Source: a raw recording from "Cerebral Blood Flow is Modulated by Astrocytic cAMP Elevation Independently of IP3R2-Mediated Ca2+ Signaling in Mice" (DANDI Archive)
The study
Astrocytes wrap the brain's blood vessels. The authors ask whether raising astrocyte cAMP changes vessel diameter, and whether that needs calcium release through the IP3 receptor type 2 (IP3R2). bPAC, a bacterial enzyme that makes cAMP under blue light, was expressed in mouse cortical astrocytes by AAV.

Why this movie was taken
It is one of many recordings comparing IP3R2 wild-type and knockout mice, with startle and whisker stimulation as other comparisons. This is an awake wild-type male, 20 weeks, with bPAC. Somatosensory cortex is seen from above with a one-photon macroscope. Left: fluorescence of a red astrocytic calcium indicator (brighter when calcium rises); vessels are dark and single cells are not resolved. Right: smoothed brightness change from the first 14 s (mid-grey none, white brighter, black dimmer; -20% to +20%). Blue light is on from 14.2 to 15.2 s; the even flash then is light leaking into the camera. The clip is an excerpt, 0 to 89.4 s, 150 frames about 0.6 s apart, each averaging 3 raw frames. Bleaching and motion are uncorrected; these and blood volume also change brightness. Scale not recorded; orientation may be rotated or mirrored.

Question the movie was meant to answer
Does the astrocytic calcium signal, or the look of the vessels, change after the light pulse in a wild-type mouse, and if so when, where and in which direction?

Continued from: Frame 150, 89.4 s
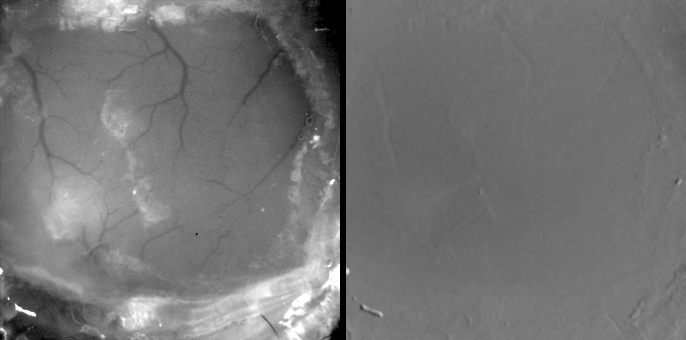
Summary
Astrocytes tile the cortex and wrap its vessels. Their calcium rises largely through Gq receptors, IP3 and IP3R2, while blue light makes bPAC synthesise cAMP, a separate messenger. The population stayed at rest until about 10 s. The preparation then shifted, most at 11.4 s, and the tissue signal rose almost simultaneously by 3 to 7% to a plateau from 12.6 to 13.8 s, probably through arousal and partly less blood absorption, before any blue light. The preparation shifted again as the light came on. After the 14.2 to 15.2 s pulse, astrocytes around the large bright patch rose to about 20% or more, peaking near 16.2 s, and the wider cortex to 7 to 9%. The signal faded in place, to about 10% beside the patch at 19.8 s and 5% at 25.8 s, as expected if pumps cleared calcium faster than it was released. Brief swings of a few percent followed until about 46 s. A shallow, cortex-wide deficit built from about 49 s and levelled off by about 65 s. No wave travelled.

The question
Partly. The signal increased after the pulse, strongly around the large patch and more weakly across the cortex, with most of the gain lost within about 5 s. Its growth in darkness near the patch favours calcium over blue-driven brightening, which in R-GECO1 decays within about 1 s [PMC3586699]. A second recording of this mouse, without a rise or comparable shift just before the light, shows the same ring and a stronger response, so earlier arousal is not required; startle by the light remains possible. The movie shows when, where and in which direction, but not that cAMP was the cause. The pial trunks looked darker from about 17 s, fading by about 36 s, while the preparation held still, so blood probably absorbed more light. Calibre did not clearly change: the central trunk may have widened by 3 to 5%, near the limit of detection. One knockout recording shows a smaller rise of about 5%, but one mouse of different sex and age cannot settle IP3R2's role.

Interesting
1. The cortex brightened before the pulse, just after the shift (11.4 to 13.8 s). Arousal-linked noradrenaline may have primed the astrocytes. Timing is clear, cause moderately likely: a later movement near 82.8 s lightened the trunks similarly but lifted the tissue only 1 to 1.5%. Track locomotion and pupil, image a noradrenaline sensor, block alpha-1 receptors, and pulse only during stillness.

2. The strongest post-light response formed a ring around a less responsive patch core, without spreading, and the same ring appears in the mouse's second recording. This could reflect local bPAC or indicator expression, with background, or injured cells in the core. The pattern is certain, its meaning is not. Map expression and GFAP histologically, image the ring and core with two-photon microscopy, and give the pulse to mice with indicator but no bPAC.

3. The later swings tracked the blood. Between about 22 and 54 s the trunks tended to look lighter when the tissue brightened and darker when it dimmed, with steady calibre. I am fairly confident that blood absorption shapes these swings, less so whether its volume or oxygenation changes, or how much calcium adds. Record reflectance at two wavelengths alongside the indicator and subtract the haemoglobin signal.

